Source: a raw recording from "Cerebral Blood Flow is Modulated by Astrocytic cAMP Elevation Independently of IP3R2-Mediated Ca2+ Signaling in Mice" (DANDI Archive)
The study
The authors ask whether a rise in astrocyte cAMP changes brain vessel diameter, and whether this needs calcium release through the IP3 receptor type 2 (IP3R2). Mouse cortical astrocytes carry, by AAV, bPAC, a bacterial enzyme that makes cAMP under blue light.

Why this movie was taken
It is one of several recordings with a 1 s blue pulse in IP3R2 wild-type and knockout mice, made to compare the genotypes; startle sessions were also recorded. This one is an awake wild-type male, 20 weeks. Somatosensory cortex is seen from above with a one-photon macroscope. A red astrocyte calcium indicator brightens as calcium rises; vessels are dark, single cells are not resolved. Left: fluorescence. Right: smoothed change from the first 14 s (mid-grey none, white brighter, black dimmer; about ±20%). Blue light is on 14.2 to 15.2 s; the even flash then is light leaking into the camera. The clip is an excerpt (raw frames 255-704 of 1600, 5 per second), 3 averaged per frame, so 0.6 s apart, 0 to 89.4 s. Blood volume, movement and bleaching also alter brightness; motion and bleaching are uncorrected. Scale not recorded; the view may be rotated or mirrored.

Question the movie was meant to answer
Does the astrocyte calcium signal or the appearance of the vessels change after the blue pulse, and if so when, where and in which direction?

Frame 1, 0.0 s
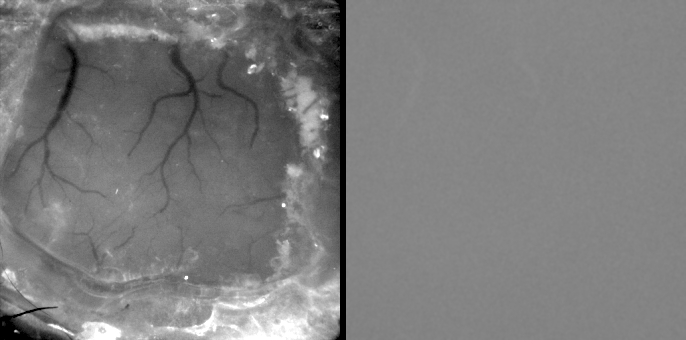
Astrocytes tile this patch of somatosensory cortex, and their endfeet wrap arterioles, capillaries and venules, so they sit between neurons and the blood supply. Their calcium normally rises when transmitters such as noradrenaline act on Gq-coupled receptors, making IP3 that opens IP3R2 on the endoplasmic reticulum. Endfeet can then release factors that relax or constrict the smooth muscle of arterioles. cAMP is a separate messenger, usually made downstream of Gs-coupled receptors. Here bPAC will make it directly inside astrocytes, bypassing the receptors, to test whether cAMP alone changes vessel calibre and whether IP3R2 calcium release is required. This wild-type animal has the full IP3R2 pathway.

Before the pulse, the astrocytes are at resting calcium: the indicator glows diffusely across the parenchyma, the pooled signal of many cells, and the change map is almost uniformly mid-grey, with no local calcium event. Branching surface vessels stand out dark because blood carries no indicator and haemoglobin absorbs light. The wide, dark trunks are probably veins, though one frame cannot establish that. Barely lighter traces along the large trunks in the map probably reflect slight movement or a small blood-volume fluctuation in the awake mouse, rather than calcium.

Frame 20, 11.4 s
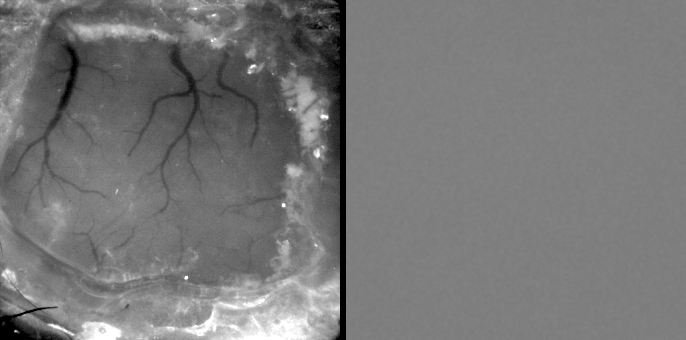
The astrocyte network stays at resting calcium through these 11 s, with no wave, patch or tissue-wide rise. In other awake-mouse studies, startle or locomotion releases noradrenaline and drives a near-synchronous astrocyte calcium rise across cortex; its absence here suggests the mouse is probably calm, though behaviour is not shown. Small IP3R2-dependent events in single cells or endfeet could still be occurring, averaged away in this pooled signal.

The surface vessels keep the same branching and apparent width. A faint dark trace along one large trunk at 9.6 s has gone by 11.4 s, the opposite sign to the faint light traces at the start, so it is probably a brief blood-volume fluctuation or slight brain movement, not a lasting calibre change. bPAC has not yet been lit, so astrocyte cAMP should be near its basal level. Because the map is referenced to this period, its flatness shows steadiness, not how high resting calcium is.

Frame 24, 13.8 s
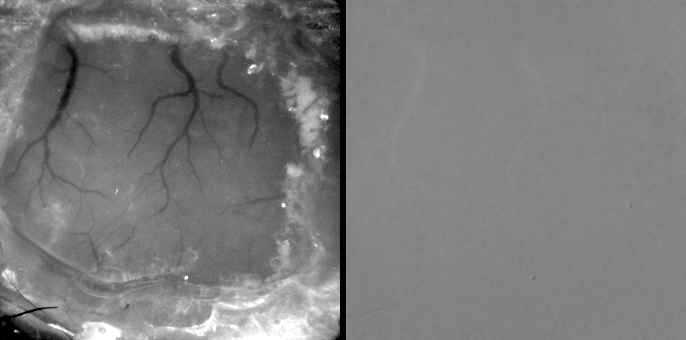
The astrocytes are still at rest just before the pulse: the parenchyma brightens only very slightly and evenly at 13.8 s, about as much as it flickers between frames, with no patch or wave to suggest IP3R2 calcium release. With bPAC essentially unlit, this is the basal-cAMP state against which the pulse must be judged.

The large surface trunks lighten faintly from 12.6 s, less clearly at 13.2 s and most clearly at 13.8 s, while keeping their branching and apparent width. A little less blood in these vessels would reduce haemoglobin absorption and do this. However, small sharp specks unrelated to vessels also leave marks in the map at 13.8 s, so the brain has probably shifted slightly. If this averaged frame catches the start of the blue light, the leak would also lift dark vessels most in relative terms. Because the traces began earlier, they cannot be credited to cAMP, and similar faint traces later would be weak evidence of a vessel response.

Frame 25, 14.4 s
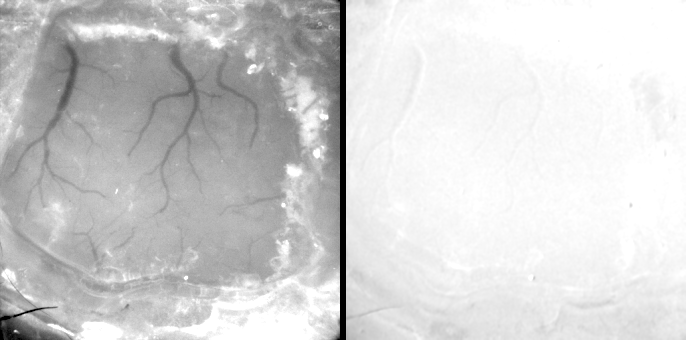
Blue light is now on, so bPAC in the astrocytes should be converting ATP to cAMP. Its flavin-binding domain responds to light within about a second, and in other work its activity outlasts a brief pulse by many seconds. Superficial astrocytes probably make the most, because tissue and blood absorb blue light. cAMP itself is not reported here. The abrupt, near-saturated brightening across cortex, bone edge and surrounding tissue alike is the light leak, not calcium: it could hide a small astrocyte rise, so calcium cannot be judged until the light goes off.

The surface vessels keep their branching and apparent width, so no calibre change is evident under the flash. The leak does not clearly lift the vessels most, as I suggested at 13.8 s: the central trunk is faintly darker than its surroundings in the map, probably because haemoglobin also absorbs the added light. The light and dark edges along the left trunk fit slight movement.

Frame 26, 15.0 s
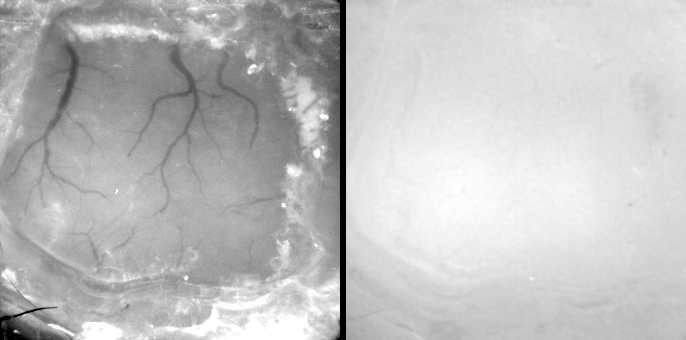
The astrocytes have probably begun to raise calcium, although leak still covers part of it. As the frame straddles the end of the pulse, the surrounding bone keeps only about 70% of the excess it had at 14.4 s, but parenchyma between and below the two large trunks keeps nearly all of its own, about 18%. The flash was close to even at 14.4 s, so leak alone should now fade alike everywhere; the cortex instead holds up best in the middle and lower left. An early astrocyte signal is the simplest reading. Some red indicators based on mApple also brighten under blue light without calcium [PMC4846379], and persistence after the light ends would help decide.

bPAC has probably made cAMP by now. The surface vessels keep their width and branching, and their edge traces have mostly faded, which fits the brain shifting back and gives no sign of dilation or constriction.

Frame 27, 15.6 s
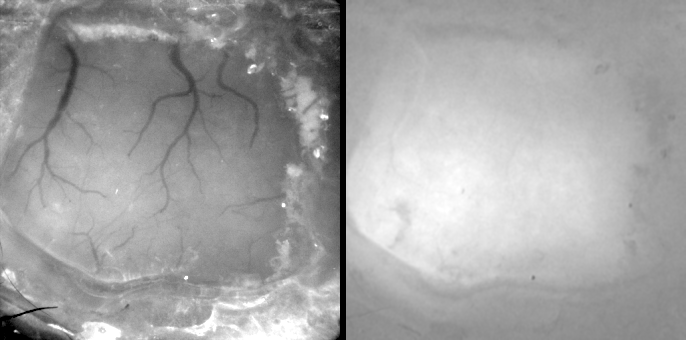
The astrocytes now give a strong signal of their own, most likely a calcium rise. The blue light is off, and the bone and surrounding tissue have fallen most of the way back towards baseline, to about 4 to 5%, yet the cortex stays 15 to 18% brighter between and below the two large trunks, weakening toward the upper and right edges. This supports the possibility raised at 15.0 s and argues against leak; the remainder over bone is probably cortical fluorescence scattered outwards. Direct blue-light activation of the indicator could also linger briefly, so a rise that grows or lasts many seconds would be better evidence.

If it is calcium, cAMP from bPAC may be promoting release through IP3R2, perhaps via PKA or Epac; a startle-evoked noradrenaline surge is another route. The gradient could reflect the light beam or expression. A small hook-shaped area at the lower left, already bright at rest, changes less in absolute as well as relative terms, so dilution by static fluorescence cannot be the whole reason; fewer expressing astrocytes or overlying material are possible.

The surface vessels keep their width, and the faint edge along the left trunk fits slight movement.

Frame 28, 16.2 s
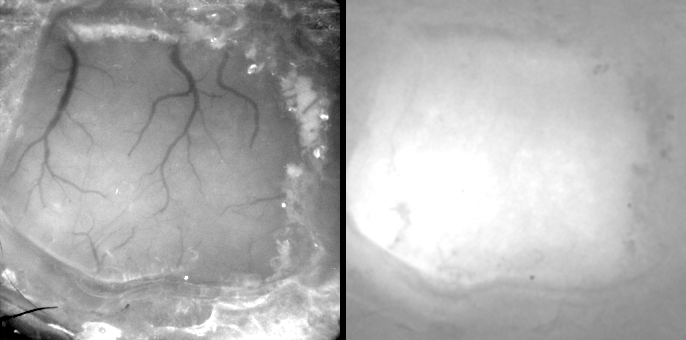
The astrocytes are still raising their calcium about a second after the blue light went off. The indicator brightens across the whole cortex, reaching the change map's limit between and below the two large trunks, where the fluorescence itself shows a rise of about 19 to 21%, up from 15 to 18% at 15.6 s. Growth in the dark argues against direct blue-light activation of the indicator, which should decay. The surrounding bone gains only about one percentage point, in step with the cortex, which fits scattered cortical fluorescence and not leak. This strengthens the calcium reading from 15.6 s.

The rise builds in place with the same gradient, rather than spreading as a front, so many astrocytes are probably responding together, as expected if bPAC makes cAMP in all of them at once. cAMP-driven release through IP3R2 is plausible, but a light-evoked startle would also look near-synchronous, and only the knockout comparison can test IP3R2.

The surface vessels keep their width and branching. The light edge along the left trunk has largely faded, consistent with movement, so calcium rises before any visible calibre change.

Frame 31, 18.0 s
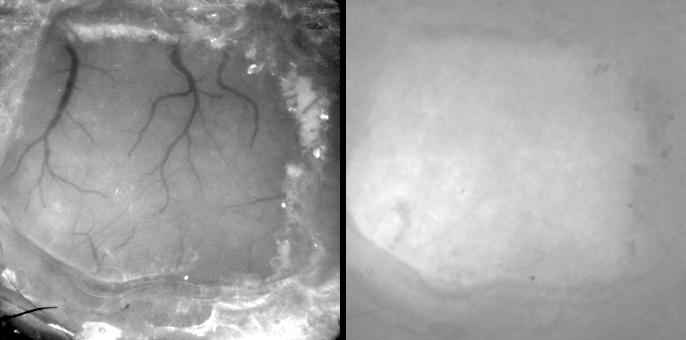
The astrocytes' calcium has peaked and is now falling. The indicator holds near its maximum through 16.8 s, about 1.5 s after the light went off, then dims at 17.4 s and more at 18.0 s. It dims across the whole cortex at once, with no front, yet stays well above baseline and strongest toward the lower left, where the response was largest.

Calcium is probably being pumped back into the endoplasmic reticulum and out of the cells faster than it is released. In other work bPAC-made cAMP outlasts a short pulse by many seconds, so calcium may be falling while cAMP is still high, perhaps because IP3R2 inactivates or its stores run down. Rising blood volume could also dim the signal by absorption.

Faint traces along the large trunks and their branches at 17.4 s mostly fade by 18.0 s, fitting slight movement. The trunks keep their apparent width, so there is no clear dilation or constriction yet.

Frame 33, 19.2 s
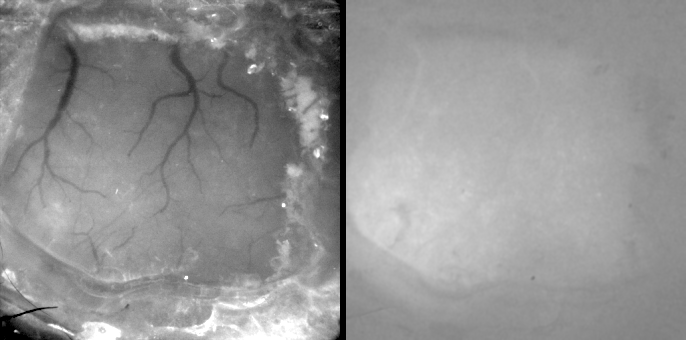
The astrocytes' calcium keeps falling: between 18.0 and 19.2 s the indicator loses roughly another quarter to a third of its remaining rise, slowly at first and then faster, across the whole cortex at once. The lower left drops from about 16% to 12% above baseline and the upper right from about 8% to 5%, so the response is shrinking in place rather than retreating from an edge. This simultaneous fall suggests that release has waned in most astrocytes while SERCA and plasma-membrane pumps clear the calcium. If cAMP outlasts the pulse, as in other work, sustained cAMP is evidently not enough to hold calcium up, or else a brief startle drove the rise. Increasing blood volume could be adding to the dimming.

Faint light traces return along the left and central trunks at 18.6 s and persist at 19.2 s. They could mean slightly less blood in these vessels, but similar traces came before the pulse, so movement remains as likely. The trunks themselves show no clear change in width.

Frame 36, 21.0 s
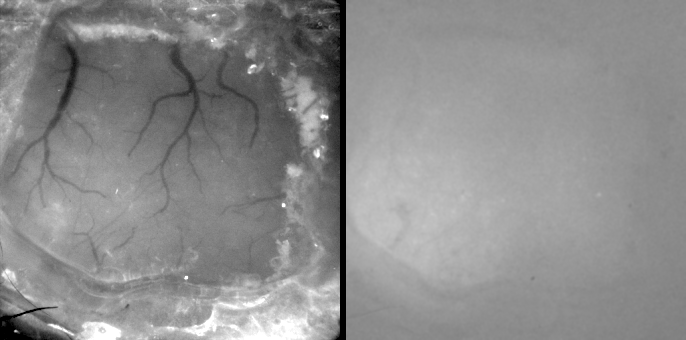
The astrocytes' calcium is still well above rest about 6 s after the light went off, but its fall is slowing. The indicator loses most between 19.2 and 19.8 s, then dims in smaller steps to 21.0 s, when the lower left still holds about 9% above baseline, some two fifths of its peak, and the upper right about 3%. A decelerating decline fits pumps clearing less calcium per second as its level drops, with some release or slow clearance keeping a plateau. The proportions across the cortex change little, so the lower-left astrocytes probably just started from a larger rise. The hook-shaped strip that responded less fades along with its surroundings, keeping about the same fraction of their signal, as fewer responding cells or static overlying material would predict. A tiny bright spot in the right-hand cortex from 20.4 s could be a local astrocyte event outlasting its neighbours.

The light traces along the trunks are largely gone by 19.8 s, so they were not the start of a sustained loss of blood; movement remains the simpler reading. The surface vessels show no clear change in width, although a change of a few percent could be missed at this resolution.

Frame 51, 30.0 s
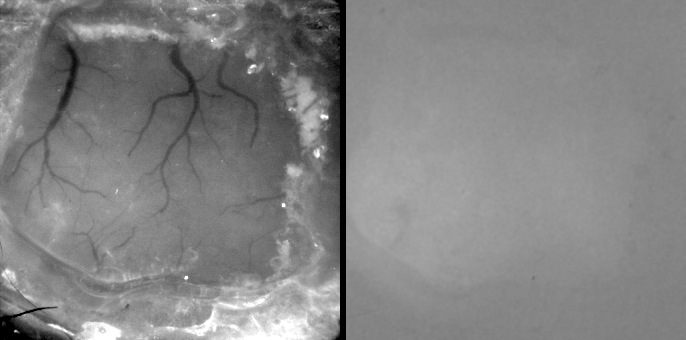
The astrocytes' signal does not fall smoothly over these 9 s: it waxes and wanes on a slowly declining plateau. In the lower left the indicator dips to about 7% above baseline at 21.6 s, climbs back to 9% by 23.4 s, dips again, then climbs to nearly 10% at 28.8 s before dropping to 5% by 30.0 s. Each swing is about 3 percentage points, larger than the roughly 1% flicker before the pulse. Central cortex follows at lower amplitude and the right less, so the same gradient persists and the lower left keeps its excess.

Repeated small calcium releases in many astrocytes are possible, with leftover cAMP or arousal as candidate drivers. A blood contribution is as plausible: the large trunks lighten slightly at both peaks, and less absorbing blood would brighten the tissue too. The surrounding bone brightens in step by about a third to a half as much, which fits scattered light but leaves room for a shared optical cause.

A tiny spot in the lower cortex stays brighter than its surroundings for most of this period, clearest at 24.0 s, and might be one local astrocyte event. The trunks show no lasting width change.

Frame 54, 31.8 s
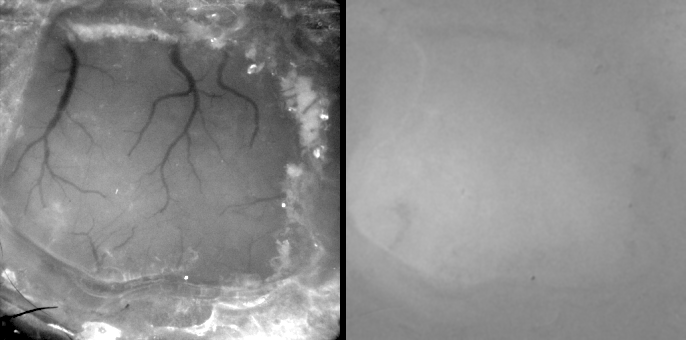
The astrocytes are probably raising their calcium again about 16 s after the pulse. The indicator climbs in steps from 30.6 to 31.8 s, by nearly 3 percentage points in the lower left and central cortex, to about 8% and 7% above baseline, while the surrounding bone gains about 1 point. It remains far below the first peak and grows in place, without a front, like the swings of the preceding seconds.

No blue light is on, so this rise has another immediate trigger. A burst of noradrenaline during movement or arousal could release calcium through IP3R2 in many astrocytes together, and lingering cAMP might make them more responsive; neither is measured. The earlier gradient and weakly responding hook-shaped strip return without light, so they probably reflect indicator expression and local tissue more than the blue beam's shape.

The left trunk also gains a faint light trace from 31.2 s, so movement or falling blood volume could contribute. The vessels show no clear width change.

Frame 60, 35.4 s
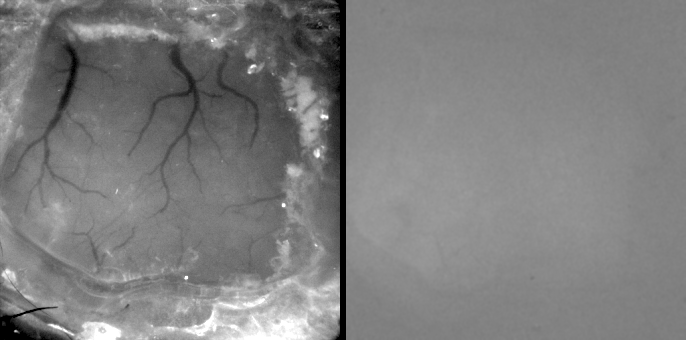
The astrocytes complete another, much smaller signal rise. The indicator peaks across central and lower-left cortex at about 32.4 to 33.0 s, at 8 to 10% above baseline and less than half the post-pulse peak. It then dims everywhere at once, fastest from 34.2 to 35.4 s, to about 3%, below its level at 30.0 s. Release has probably stopped in many cells together while pumps clear the calcium. The fall over a few seconds resembles the first transient, so similar clearance may be at work.

Because a tissue-wide rise can occur without blue light, the first could also have included an arousal-driven part; its tight timing and larger size still favour the pulse as its trigger. Around this peak, faint displaced edges appear along the left trunk and at the hair-like strand outside the cortex, so the mouse probably moved, consistent with noradrenaline release but also a possible source of artefact.

The surface trunks show no clear width change. A faint dark trace on a small lower-left branch at 35.4 s could be slightly more blood or a shift.

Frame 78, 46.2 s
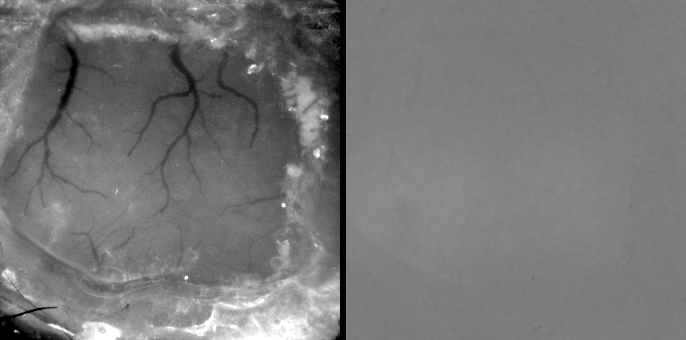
The astrocytes drop back close to resting calcium by 46.2 s, but not smoothly: two small rises interrupt the return. The indicator brightens over central and lower-left cortex to 39.0 s, falls by 40.8 s, brightens again at 42.6 to 44.4 s, then fades to a trace. Both rises are far smaller than the post-pulse one and grow in place.

Such waxing and waning could be small, arousal-linked calcium releases through IP3R2, perhaps favoured by leftover cAMP. Slow vasomotion is another candidate, since changing blood volume alters absorption. The hook-shaped strip lags its surroundings each time, which favours an indicator change: absorption should scale static fluorescence too, unless that material lies above the vessels.

The two large trunks lighten faintly at 42.6 s and mostly recover by 44.4 s while the cortex stays bright, so this was a brief shift or blood-volume change. The dark branch trace at 35.4 s has gone, and no width change is visible about 30 s after the pulse.

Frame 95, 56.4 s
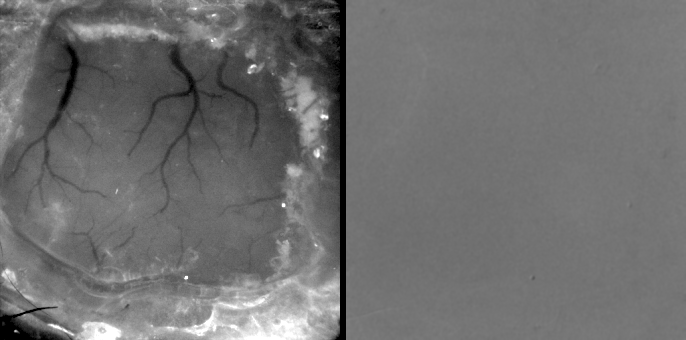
The astrocytes make no distinct further calcium rise here, and the signal falls slightly below its pre-pulse level. Lower-left and central cortex stays about 1% above baseline from 46.8 to 51.6 s, with a flicker to 2% at 51.0 s that is no larger than flicker before the pulse. It drops across the tissue by 52.8 s, partly recovers at 54.6 s and is dimmer still at 56.4 s, about 2% below baseline.

The undershoot need not mean calcium below rest. The surroundings are also about 1.5% darker at 56.4 s, so bleaching or dimmer illumination explains much of it, but the cortex darkens a little more. More blood in arterioles and capillaries, absorbing light, is another candidate, and dilation could do this; no visible vessel proves it.

The vessels give the clearer event: the large trunks lighten from 49.8 s, most strongly at 51.0 s, when they lose about a tenth of their contrast with the tissue, then mostly recover by 52.8 s and lighten weakly again at 54.6 s. Less blood, or better-oxygenated blood that absorbs less, could do this, and the tissue's flicker at 51.0 s may share that cause. The central and right trunks keep their width; the left may narrow by a few percent, close to the measurement limit.

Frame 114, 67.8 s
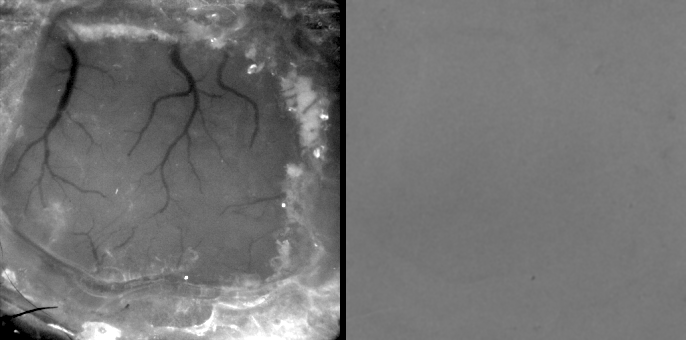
The astrocytes stay near resting calcium here, with no new tissue-wide rise in these frames. Lower-left and central cortex stays about 2 to 3% below its starting level, while upper and right cortex recovers to within about 1%. The surrounding bone is also about 1% down, so bleaching or illumination accounts for part of the deficit; calcium a little below its starting level, or more absorbing blood, could explain the rest.

The surface vessels show the clearest change. The large trunks lighten from about 57 s, the traces fill them and their branches by 60.6 s, persist to about 65 s, and mostly vanish by 66.0 s. The trunks lose about a tenth of their contrast with the tissue across their whole width. Loss of focus large enough to do this should make them look clearly wider, and they do not: the central and right trunks keep their width, and the left may be narrower by up to about 5%. Less blood in them, or faster flow bringing better-oxygenated, less absorbing blood into veins, therefore fits better than movement, though fine sharp structures lose a little contrast too, so a slight focus shift is not excluded. Starting over 40 s after the pulse, and resembling the episode at 51.0 s, this is weak evidence of a cAMP effect.

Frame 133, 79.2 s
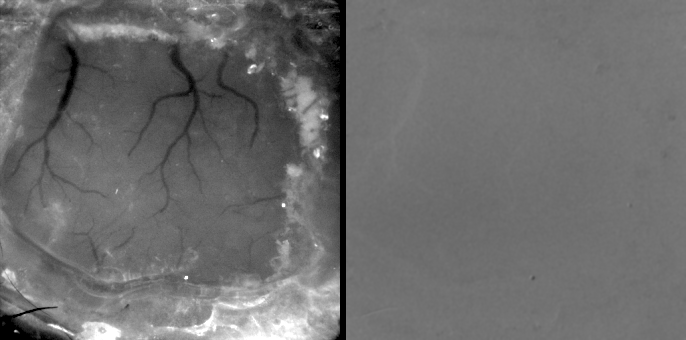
The astrocytes remain near resting calcium a minute after the pulse, with no new tissue-wide rise in these frames. Central and lower-left cortex is about 3% below its starting level by 77.4 to 79.2 s, and the surrounding bone about 2%, so most of this is shared and probably bleaching or illumination. Calcium a little below its starting level or more absorbing blood could explain the small remainder.

The large trunks repeat their earlier lightening: a faint trace on the left trunk around 71 s gives way by 75.6 s to traces filling both trunks and their branches, again about a tenth of their contrast, which mostly fade by 77.4 s, leaving a weak left-trunk trace. The trunks lighten across their width without broadening, as defocus should make them, so less blood or better-oxygenated blood is the likelier cause; a slight shift of the brain may add to it. Slow vasomotion could produce such episodes, but they come at uneven intervals, near 51, 61 to 65 and 76 s, and do not establish a rhythm. The left trunk may narrow by a few percent, near the measurement limit, and the others do not, so this is weak evidence for a cAMP-driven vessel response.

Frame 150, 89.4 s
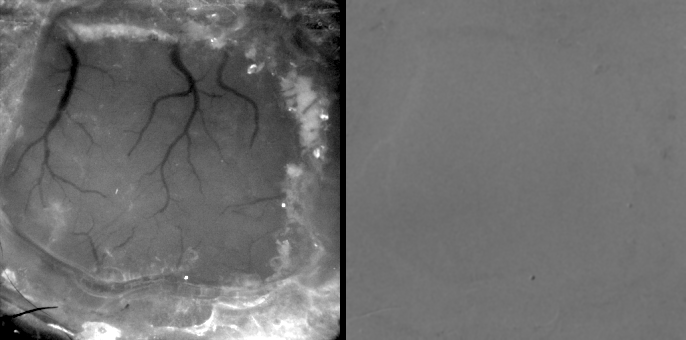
The astrocytes end the clip near resting calcium, with no new tissue-wide rise over these last 10 s. Lower-left and central cortex stays about 2 to 3% below its pre-pulse level, flickering by about 1%, and the surrounding bone about 2% below, so the deficit is steady and mostly shared, as bleaching would give. A small part could be lower calcium or more absorbing blood.

The large trunks keep lightening briefly and weakly, near 80.4, 82.8, 85.2 and 88.2 s, each time with a slight brightening of the cortex. A faint left-trunk trace remains between them. Small fluctuations in blood volume or oxygenation fit this, with slight movement an alternative.

Across the clip, the astrocytes' clear response to the pulse is one large, near-synchronous calcium rise, peaking at about 22% within 2 s of light-off and mostly cleared by 30 s. The surface vessels show no clear width change within about 5%, though the trunks repeatedly lighten in the second half; smaller changes, or changes in unresolved arterioles, could be missed. This is consistent with cAMP driving calcium release, but dependence on IP3R2 needs the knockouts, and a startle contribution needs light controls without bPAC.

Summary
Astrocytes sense transmitters and contact vessels through their endfeet. Their calcium usually rises when Gq-coupled receptors generate IP3, which opens IP3R2; here blue light makes bPAC produce cAMP directly. The astrocytes rested until 13.8 s, without a tissue-wide calcium event. Light leak hid them at 14.4 s, but at 15.0 s the cortex already held its brightness while bone faded, and by 15.6 s it stayed 15 to 18% up in its most responsive part with the light off. The signal grew in the dark to about 22% at 16.8 s, most likely a near-synchronous calcium rise, strongest between and below the two large trunks. It fell in place to about 9% in the lower left by 21.0 s. It then waxed and waned on a falling plateau, with peaks near 23, 29, 32 to 33, 39 and 43 to 45 s, and by 46 s only about 1% remained. From 52 s it lay slightly below baseline, a deficit largely shared with bone. The surface trunks kept their width within about 5%, but lightened clearly near 51, 61 to 65 and 76 s.

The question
The movie answers partly. The astrocyte signal increases after the pulse: it is evident from 15.6 s, peaks at 16.8 s, is strongest in lower-left and central cortex, and has lost half its peak by about 19.5 s. Exact onset during the light is hidden by leak. Vessel width shows no clear change; trunks lose about a tenth of their contrast in three later episodes, without the broadening expected from defocus, so less or better-oxygenated blood is likely. Starting 35 s after the pulse, these cannot be tied to it. Small changes, or changes in unresolved arterioles, could be missed.

Other recordings of this dataset limit the cause. A second pulse recording of this mouse, with a similar flash, brightened by only about 3 to 6%, so direct photoactivation of the indicator cannot easily explain 22%, but neither is a large response guaranteed. Two other wild-type mice reached about 20% or more. One knockout brightened by about 9 to 12% at the same delay, so either part of the signal does not need IP3R2 or it is not calcium; single recordings cannot settle that. This mouse's startle session stayed within about 1%, which weakens startle as the cause, although startle times are not stored and brief events were averaged.

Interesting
1. After the main response the signal rebounded without light at least five times between 22 and 45 s, by about 3 to 4.5 percentage points each, against about 1% flicker before the pulse. Lingering cAMP might sensitise release, arousal might recur, or blood absorption might fluctuate, since trunks lightened at several peaks. Confidence that they occurred is high; in a calcium cause, low to moderate. Test with haemoglobin correction, pupil and locomotion tracking, noradrenergic block and bPAC-free light controls.

2. The calcium signal grew for about 1.5 s after light-off, then halved within about 3 s. bPAC activity decays over about 10 s after a brief pulse in expressing cells [PMC8522238], so release may be limited by IP3R2 inactivation or store depletion while cAMP stays high. Confidence in the timing is high; in the mechanism, low. Test with a cAMP sensor alongside calcium, paired pulses and store measurements.

3. Lower-left and central astrocytes responded most, both after the pulse and in the later unlit rises, although the flash was nearly even. This favours uneven indicator or bPAC expression over beam shape, though regional responsiveness is possible. Confidence is moderate in the pattern and low in the cause. Test by mapping bPAC and indicator histologically and shifting the beam.

